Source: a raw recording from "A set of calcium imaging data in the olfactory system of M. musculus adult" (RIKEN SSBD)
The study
In vivo two-photon GCaMP imaging in adult mice, at several stages of the olfactory system, compares activity during nasal airflow and during odors at several dilutions. Many recordings are narrow strips scanned at about 28 Hz to follow single sniff cycles.

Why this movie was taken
It is one trial of a series that also includes increased-airflow trials. Odor: amyl acetate 1:2000 (inferred from the file label). Target: olfactory bulb glomeruli, mitral/tufted cell dendrites (inferred); GCaMP variant not recorded. Artificial sniffing, one cycle per 0.6 s (inferred). Both panels show the same 509 x 24 µm strip, 0.66 µm per pixel after 3x enlargement. Top: gray fluorescence, lightly smoothed. Bottom: dF/F against the 36-41 s mean, 4 µm blur: black no change, red +30%, yellow +80%, white +150% or more, blue -25%, cyan -50%. Frames are 0.106 s apart, each the mean of 3 scans, covering 36.0-63.9 s of a 70 s recording. Stimulus times are not recorded; onset near 43 s is inferred from sampled trials of the series, offset unknown. No motion or bleaching correction; detector offset not subtracted. No breathing trace.

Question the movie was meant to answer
Does fluorescence along the strip change during the odor trial, where and when, and does it follow the sniff cycle?

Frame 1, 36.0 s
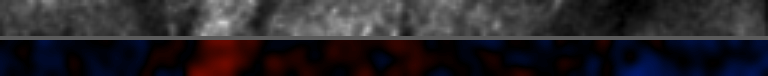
The strip crosses the glomerular layer of the olfactory bulb, where axons of sensory neurons expressing the same odorant receptor converge and release glutamate onto the apical tufts of mitral and tufted cells. If the labelling is as inferred, GCaMP reports calcium entering those tufts through glutamate receptors and voltage-gated channels, while periglomerular and short-axon cells restrain both the input and the tufts. Each inhalation delivers odor in a pulse. In other work, airflow alone also drives some glomeruli, partly because olfactory sensory neurons are mechanosensitive (PMC12506969, PMC3027679). The trial therefore asks which glomeruli amyl acetate recruits beyond this airflow rhythm, and whether any are suppressed.

The bulb is now in its pre-odor state, about 7 s before the inferred onset. Resting fluorescence is patchy, with brighter neuropil domains, probably glomeruli or parts of them, separated by dim gaps that may hold periglomerular somata or vessels. One compact, bright domain about 40 µm wide sits roughly 10% above its own baseline mean, while its broader neighbour is raised by only about 2% and the dim far region is about 3% below. This tuft has probably just caught an airflow-driven or spontaneous calcium transient. A single frame cannot show sniff locking, and the weak patches elsewhere are within likely noise.

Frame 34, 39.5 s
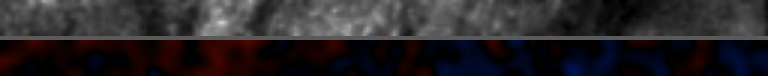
Airflow already paces part of the bulb before the inferred odor onset. The opposite-end neuropil and the broad neighbour each rise and fall by about 4–5% once per 0.6 s, but roughly half a cycle apart: the opposite end peaks at 37.0, 37.6 and 38.1 s, the broad neighbour at 37.3, 37.8 and 38.4 s. This period matches the inferred artificial sniff, so the two probably receive airflow-driven input at different phases, or one is inhibited while the other is excited. Neuropil between the broad neighbour and the dim gap shows almost no such rhythm, and the anatomy moves by less than about 0.3 µm, so in-plane motion is an unlikely source; focus movement is not fully excluded.

The compact domain behaves differently. Its calcium falls from about 8% above its mean to 13% below within 0.7 s, stays low until about 37.4 s, then climbs over some 2 s to about 10% above at 39.3 s. This swing lasts several sniffs and carries little sniff rhythm, which points to slow spontaneous bursting or drifting excitability rather than cycle-by-cycle drive. The dip need not be inhibition, because the reference mean includes such bursts.

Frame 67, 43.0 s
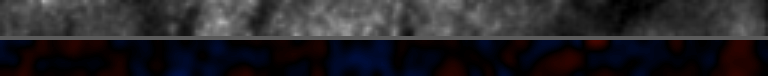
The tufts keep their separate pre-odor rhythms, and no odor response has appeared by the inferred onset at 43.0 s. The compact domain repeats its slow swing: its calcium stays about 10–13% above its mean at 40.0–40.7 s, crosses the mean near 41.2 s, bottoms at about 15% below at 42.1 s and is back at baseline now. The repeat points to recurring bursts of activity lasting several sniffs, probably spontaneous or shaped by periglomerular inhibition, with hardly any 0.6 s component.

The opposite end and the broad neighbour continue to alternate once per 0.6 s. At 42.4 s the opposite end is at a sniff peak, about 7% up, while the broad neighbour is in its trough, and they reverse by 42.7 s, when the broad neighbour is about 8% up. The middle neuropil stays nearly flat apart from one 5% transient at 41.4 s.

The compact domain's dip began before the inferred onset, so odor-evoked suppression is not established. Its slow range, about 15% below to 13% above, is the floor its odor response must exceed; the other domains have smaller floors of their own.

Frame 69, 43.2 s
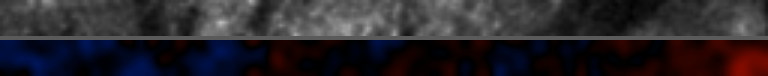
The glomerular tuft at the far end of the strip, beyond the dim gap, may be starting to respond. Its calcium is at baseline at 43.1 s, then its brightest part climbs to roughly 12–17% above its mean within about 0.1 s, with the rest of the domain up by only about 4%. Such a fast, local rise would fit sensory axons releasing glutamate nearly synchronously and depolarizing the mitral/tufted dendrites, probably as an inhalation reaches the epithelium. Its timing matches the inferred onset, so this could be the first odor-laden sniff.

The rise is seen at only one moment, but this end of the strip had fluctuated by no more than about 6% before, so the hotspot already exceeds its own pre-odor range. The compact domain and the opposite end sit about 4% below their means and the broad neighbour is near its own, all within their usual variation. The rise is therefore not shared along the strip, and these dips do not show lateral inhibition.

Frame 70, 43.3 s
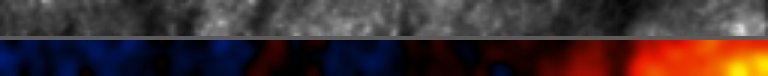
The glomerulus at the far end is now strongly activated, so the weak rise at 43.2 s was probably the leading edge of an odor response. Within about 0.1 s, calcium rises to roughly 30–45% above the mean across about 90 µm of neuropil, and to about 60–80% where the rise began, many times its pre-odor fluctuation. Its raw fluorescence also brightens while the anatomy holds position, which argues against a focus shift.

The spread fits convergent sensory axons releasing glutamate nearly synchronously across one glomerulus, depolarizing many mitral/tufted dendrites together, perhaps aided by dendritic coupling. The early hotspot may hold denser input or better-labelled dendrites. The sharp edge suggests a glomerular border; the weaker rise of about 15% beyond it could be neighbouring dendrites or out-of-focus light.

The compact domain and opposite end remain only about 4–5% below their means, so recruitment is selective, but lateral inhibition is not shown. One rise cannot establish sniff locking of the odor response.

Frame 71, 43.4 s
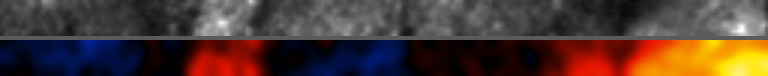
The compact glomerular domain now joins the far-end glomerulus, about 0.1–0.2 s behind it. Its calcium jumps from about 4% below its mean to about 20% above within 0.1 s, reaching 30% in its brightest part, and its raw fluorescence brightens in place. The lag could mean that its sensory neurons are less sensitive to amyl acetate and reach threshold later in the inhalation, or that periglomerular inhibition delays its tufts. The level is only modestly above the 13% this domain reached before the odor, but those earlier rises took many frames rather than one, so a new, synchronous input is more likely than another slow burst.

The far-end glomerulus keeps gaining calcium, to roughly 55–60% across most of its width and about 85% at the hotspot. Its slower spread suggests continued glutamate input, though GCaMP kinetics also smooth the rise. Neuropil across the dim gap reaches about 25% with its own local peak, making out-of-focus light alone less likely. The broad neighbour is about 2–7% low, as in its usual sniff trough, and the opposite end about 5% low, so recruitment is still selective.

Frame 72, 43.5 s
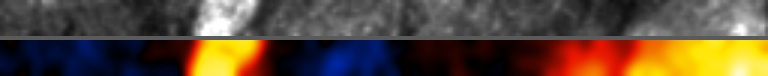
The compact glomerulus is now strongly activated, so its rise at 43.4 s was the foot of an odor-timed response rather than another slow burst. Its calcium climbs from about 20% to roughly 75–90% above its mean within 0.1 s, more than five times its largest pre-odor rise, and its raw fluorescence brightens across the whole domain. Such a late but steep rise suggests that its mitral/tufted dendrites are recruited nearly together once input overcomes threshold or periglomerular inhibition, perhaps with regenerative bursting; GCaMP's nonlinearity could also sharpen it.

The far-end glomerulus started earlier but is now rising more slowly, to about 73% across most of its width and about 100% at the hotspot, so it may be nearing the peak of its first sniff.

The broad neighbour, only tens of micrometres from the compact domain, is about 3–9% below its mean. That is close to the trough it reaches on every sniff, so its tufts receive little net odor excitation, and lateral inhibition need not be invoked. The opposite end, which rises by about 45% in the increased-airflow trial of this field, stays about 4% low here, which argues against a rise in airflow as the stimulus.

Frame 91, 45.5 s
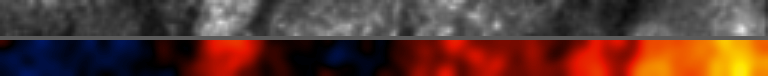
The two responding glomeruli now follow different time courses: the compact one is strongly phasic, the far-end one is re-excited with every sniff. The compact glomerulus peaks at roughly 130–145% above its mean at 43.7 s, falls steadily to 50% by 44.6 s and is at about 22–27% by 45.1–45.5 s. Because the far-end tufts stay active, loss of odor alone is an unlikely cause. Receptor-neuron adaptation, presynaptic inhibition of their terminals or periglomerular inhibition of the tufts could each curtail it, with GCaMP decay slowing the apparent fall. In other work, adapting calcium responses of mitral/tufted tufts largely mirror adapting glutamate input (PMC8059884).

Far-end calcium peaks at 43.6, 44.2, 44.7 and 45.3 s at 73–86%, with troughs of 50–60% between. Peaks one per 0.6 s, timed within about 0.1 s of the opposite end's airflow peaks, show odor drive gated by the sniff.

The neuropil between the broad neighbour and the dim gap jumps to about 20% at 43.9 s, ebbs to 8–10%, then jumps again to 18% at 45.5 s. Against its own variation of 1–2% this is a real response, delayed and not repeated on each sniff, probably another glomerulus firing intermittent bursts. The broad neighbour keeps its small sniff rhythm.

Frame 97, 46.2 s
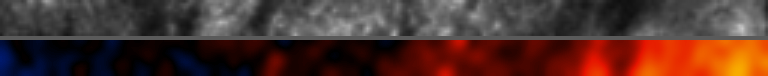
The far-end glomerulus completes another sniff cycle of excitation, while the compact glomerulus sinks to baseline. Far-end calcium dips to about 44% above its mean at 45.7 s, climbs to about 65%, with the hotspot averaging 90% and its brightest part above 100%, at 45.9 s, and falls to about 40% by 46.2 s. This continues the 0.6 s series of peaks since 43.6 s and fits a pulse of inhalation-locked glutamate riding on a sustained response. The local peak in the dim gap rises and falls with this glomerulus, from 30% to 37% and down to 25%, so it may share its input or out-of-focus light.

The compact tufts decline from about 24% to 2% above their mean. The fall pauses while the far end peaks and steepens as it drops, so a small sniff-linked input probably rides on the fading response. Adaptation or inhibition has evidently removed most of the initial drive.

The middle neuropil reaches 19% at 45.7 s, then ebbs to about 9–12% over several frames. This is the decay of its second burst rather than a fixed sniff phase. The broad neighbour's swings of about 5% remain opposite to the far end's.

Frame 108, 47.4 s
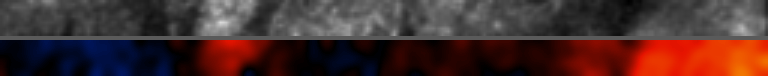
The far-end glomerulus is still re-excited once per sniff, while the compact glomerulus partly recovers. Far-end calcium reaches about 56% above its mean at 46.5 s, falls to 34% at 46.8 s, climbs to 53% at 47.1 s and drops to 35% by 47.4 s. Peaks and troughs at 0.6 s intervals match the airflow rhythm at the opposite end, so repeated inhalation-locked glutamate input is now well supported, although breathing itself was not recorded. Calcium never returns to baseline between cycles, consistent with sustained drive plus slow GCaMP decay.

The compact tufts rise from near baseline to about 13% at 46.5 s and 20% at 47.2 s, then begin to fall. Some input therefore still reaches them, though this rebound only slightly exceeds their pre-odor bursts.

The broad neighbour is about 4–6% low at the far-end peaks and about 5% up at the 46.8 s trough. It kept this size of swing, and this timing against the opposite end, before the odor, so an airflow-driven phase difference explains it without odor-evoked lateral inhibition. The middle neuropil settles to 3–4%.

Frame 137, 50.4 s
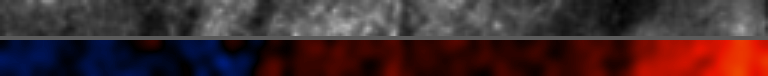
The compact glomerulus has now lost its net odor response, while the far-end glomerulus is still re-excited on every sniff. Compact calcium falls from about 16% above its mean to 6% by 47.9 s, hovers around baseline until about 49 s, then lies near 5% below. Small sniff-timed rises of a few percent persist on this decline, so some input still arrives. Receptor-neuron adaptation or inhibition may have removed the rest; the low level is within the pre-odor range, so active suppression is not shown.

Far-end calcium peaks at 47.7, 48.3, 48.9, 49.6 and 50.1 s at 45–52% above its mean, with troughs slipping from about 31% to 24%; the hotspot swings between roughly 40% and 75%. The response is therefore a train of sniff pulses on a slowly shrinking base, which suggests slight adaptation of a persistent odor input rather than a slow wave.

The dim-gap peak still follows the far end, at a declining level. The broad neighbour's rise from near baseline to about 6% at 50.4 s is its ordinary sniff peak, falling as before when the far end is in its trough.

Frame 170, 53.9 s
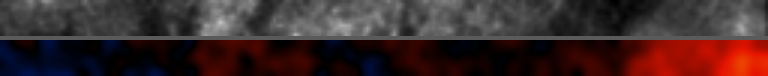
The far-end glomerulus has settled into weaker but regular sniff pulses, while the compact glomerulus has returned to swings of pre-odor size. Far-end peaks drop to about 35% at 50.7 s and stay at 33–38% through 53.7 s, each separated by a trough near 17–21%; the hotspot swings between about 26% and 56%. The decline has thus largely levelled off, probably because each inhalation still delivers receptor input that balances adaptation and inhibition. Repeated fresh pulses make slow clearance after odor offset unlikely.

The compact tufts dip to about 10% below their mean at 51.1, 51.7 and 52.2 s, with partial returns between, then drift up to reach about 11% above at 53.8 s. A small sniff rhythm of about 4% in each direction, peaking close to the far end's peaks, rides on this slow swing. Recurrent bursting or waning periglomerular inhibition could explain the slow part; the dip is no deeper than those before odor, so it does not show odor-evoked suppression.

The opposite end swings about 3% around a level some 2% below its mean, so it shows its airflow rhythm but little odor effect.

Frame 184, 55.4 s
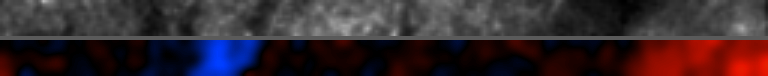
The far-end glomerulus is still rhythmically re-excited, while the compact glomerulus loses calcium in steps. Far-end calcium peaks at about 35% above its mean at 54.4 s and 32% at 55.0 s, with a trough of 18% at 54.7 s, then drops to about 19% at 55.2 s and stays there until 55.4 s. These peaks keep the 0.6 s spacing and fit sniff-paced glutamate input, though they shrink slightly.

The compact tufts fall from about 6% above their mean to 7% below by 54.1 s, return briefly to 2% above at 54.4 s, dip to 9% below at 54.7 s and reach roughly 17% below by 55.4 s, with the core near 22% below. Their raw fluorescence dims while neighbouring anatomy holds position, so calcium probably fell locally, through lost input or periglomerular inhibition. The dip only slightly exceeds the deepest one before odor, so odor-evoked suppression remains unproven.

The broad neighbour is slightly low when the far end is high and about 3–7% raised at 54.7 and 55.2 s, its usual opposite sniff phase. The opposite end also keeps its small airflow rhythm, so its dips are not bleaching.

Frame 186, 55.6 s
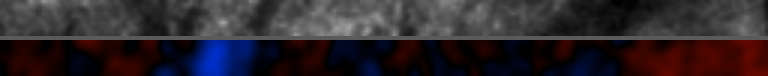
The far-end glomerulus misses a sniff pulse, and its calcium falls to the lowest level since the odor response began. The next peak was due at about 55.5–55.6 s, 0.6 s after the last, but calcium instead drops from about 18% above its mean to 9%. The hotspot falls from about 24% to 10%, losing its lead over the surrounding neuropil, and its raw fluorescence dims in place. A drop this fast suggests that glutamate input paused, leaving mitral/tufted dendrites to clear calcium, with stronger periglomerular inhibition as an alternative.

The sniff itself has not stopped: the opposite end reaches its regular airflow peak, about 6% up, at 55.5 s, just when the far-end pulse should have come, and the broad neighbour sits in its opposite-phase trough. Airflow continuing without the far-end pulse makes odor offset the likeliest cause, although one missed pulse alone cannot prove it.

The compact tufts stay about 13–17% below their mean, with only a slight upturn, so whatever lowered them still holds.

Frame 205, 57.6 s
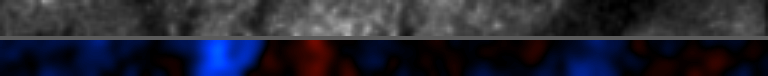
The far-end glomerulus has lost its odor response. Its calcium falls from 9% above its mean at 55.6 s to about 2% by 55.9 s, and stays within 3% of baseline afterward. Over these two seconds the opposite end and the broad neighbour go through more than three further airflow cycles at their usual opposite phases, yet the far end gives no pulse. Sniffing continues without re-excitation, so odor has probably gone; complete adaptation is less likely after such a long plateau. The dim-gap peak, which had followed the far end, falls to about 6–8% below its mean.

The compact tufts ease to about 8% below their mean at 56.2 s, then sink steadily to about 19% below by 57.6 s, with the core near 25% below. This low state is slightly deeper and already longer than the earlier dips, and its stable borders argue against a focus shift. Lost excitatory input, post-odor adaptation or periglomerular inhibition could explain it. It began before the far end went quiet, so offset alone did not trigger it.

The broad neighbour's near half peaks at 5–8% at 55.8, 57.0 and 57.6 s, part of its regular 0.6 s airflow rhythm.

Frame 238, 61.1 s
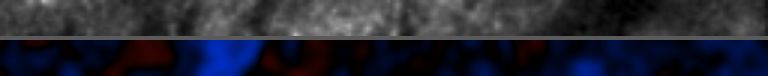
The compact glomerulus remains in its prolonged low-calcium state, without a clear recovery. Its tufts lie roughly 10–20% below their mean, easing to 11% below at 58.9 s and 8% below at 59.6 s but sinking again to 20% below at 60.6 s. The state has lasted about 6 s since 55.0 s, against dips of at most 1.4 s before odor, yet it is only slightly deeper than they were. The tufts may therefore be sitting near their resting floor without the bursts that raised the reference mean, through adapted or lost input or continued periglomerular inhibition. In other work, suppressed mitral/tufted calcium was nearly always accompanied by reduced glutamate input (PMC8059884), which favours lost excitation. The short upturns fail to grow into the bursts seen before odor.

The far-end glomerulus stays within about 3% of baseline, supporting odor loss rather than a pause between inhalations. The dim gap stays about 3–10% low, although its faint signal makes this uncertain.

The broad neighbour keeps its airflow rhythm, with near-half peaks of 5–6% until 58.8 s, then drifts a few percent lower while the compact tufts stay low, so the two are not simply reciprocal.

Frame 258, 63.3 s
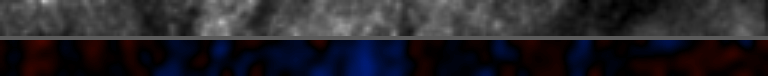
The compact glomerulus leaves its prolonged low-calcium state. Its tufts swing between about 8% and 17% below their mean until 62.8 s, then rise to about 9% below at 62.9 s and 2% below at 63.3 s, with raw fluorescence brightening in place. Recovery within about half a second after roughly 8 s of depression rules out bleaching as the main cause. It suggests that excitatory input or bursting has returned, or that periglomerular inhibition has lifted. The rise resembles pre-odor swings, so lasting recovery remains unproven.

Airflow still paces the rest of the strip. The opposite end peaks at 61.6, 62.2, 62.7 and 63.3–63.4 s, about 3–4% up, while the broad neighbour dips to about 8–9% low in its deeper half near those moments and recovers about 0.3 s later. This is the same half-cycle offset as before odor, so it reflects a stable difference in sniff phase between glomeruli, or rhythmic inhibition of one by the other.

The far-end glomerulus stays within about 3% of baseline, so its odor response has not returned.

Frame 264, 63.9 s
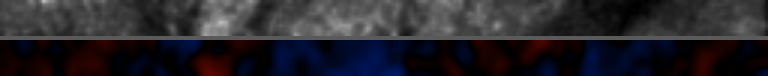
The glomerular tufts are back to their pre-odor pattern of slow swings in the compact glomerulus and airflow-paced rhythms elsewhere. The compact glomerulus sinks from near baseline to about 8% below its mean at 63.5–63.6 s, then climbs to about 3% above at 63.9 s, reaching 11% in its brightest part, with raw fluorescence brightening in place. This strengthens the case that it has left its low state, probably through renewed excitatory input or reduced periglomerular inhibition.

The opposite end is about 3% up at 63.4 s, 5% down at 63.7 s and rising again at 63.9 s. The broad neighbour does the reverse, moving from about 5–9% low at 63.4 s to its mean at 63.6 s before dipping again. The same half-cycle offset has held before, during and after the odor response, so it is a property of the airflow-driven activity rather than an effect of amyl acetate. Sniff-linked focus movement is not fully excluded, but the intervening middle neuropil shows no comparable rhythm.

The far-end glomerulus shows only changes of about 2%, so its selective odor response remains over.

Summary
Olfactory bulb glomeruli pool axons from sensory neurons that share an odorant receptor. Their glutamate raises calcium in mitral/tufted tufts, which GCaMP probably reports here, while periglomerular inhibition shapes the result.

Before odor (36.0–43.1 s), the opposite end and the broad neighbour swung by about 4–5% once per 0.6 s, half a cycle apart, while the compact glomerulus swung slowly between about 15% below and 13% above its mean. The far-end glomerulus began rising at 43.2 s and reached about 40% at 43.3 s; the compact one followed at 43.4 s. The compact response peaked at 130–145% at 43.7 s, fell to baseline by 46.2 s, rebounded to 20% at 47.2 s and was gone by 48–49 s. The far end gave 20 sniff pulses: peaks fell from 73–86% to 32–38%, troughs from 60% to 17–20%. The last pulse came at 55.0 s, and baseline was reached by 55.9 s, while the airflow rhythm elsewhere continued. The middle neuropil gave two bursts of about 20%, at 43.9 and 45.5 s. The broad neighbour showed no clear odor response.

The compact tufts stayed about 10–20% low from about 55 to 63 s, then recovered.

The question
Largely answered. Fluorescence changes selectively: the far-end glomerulus responds from 43.2 to about 55.6 s, the compact one mainly from 43.4 to about 45.5 s, and the middle neuropil briefly and weakly.

The activity follows the sniff. Far-end peaks recur every 0.60 s for 12 s, with swings several times larger than before odor, timed close to the opposite end's airflow peaks. The opposite end and broad neighbour keep the same rhythm throughout, unchanged by odor. Without a breathing trace, absolute inhalation phase cannot be assigned, and the 0.6 s sniff is itself inferred.

The increased-airflow trial of the same field looks different: the opposite end rises by up to 45% and the broad neighbour by up to about 15–25%, while the far end rises only briefly, to about 20%. The far-end response here is therefore not an airflow change, though amyl acetate as its cause rests on the file label. Suppression is not established.

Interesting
1. The compact glomerulus starts 0.1–0.2 s later, peaks higher and fades within seconds, while the far end persists. Receptor adaptation or periglomerular and presynaptic inhibition could differ between them; in other work, such differences largely mirror glutamate input (PMC8059884). The difference is clear in this trial; its cause is unknown. Repeat trials across dilutions, image sensory terminals alongside tufts, and block GABA receptors.

2. The compact tufts stay low for about 8 s, starting before the far end goes quiet. No other dip of this glomerulus, here or in the airflow trial, lasts more than about 2 s, so the low state is convincing. It could be inhibition, lost excitatory input, or a resting floor below a mean raised by bursts; active suppression is uncertain. Compare repeated odor, airflow-only and no-airflow trials, with glutamate imaging of the input.

3. The opposite end and the broad neighbour alternate half a sniff apart before, during and after odor, and the same opposition appears in the airflow trial. The rhythm is sharply bounded by glomerular borders and nearly absent in the middle neuropil, and in-plane motion is negligible, so different sniff phases or reciprocal inhibition are more likely than movement. Confidence in the rhythm is high, in its mechanism low. Record sniff phase, add a calcium-insensitive reference to exclude focus movement, and block GABA receptors.

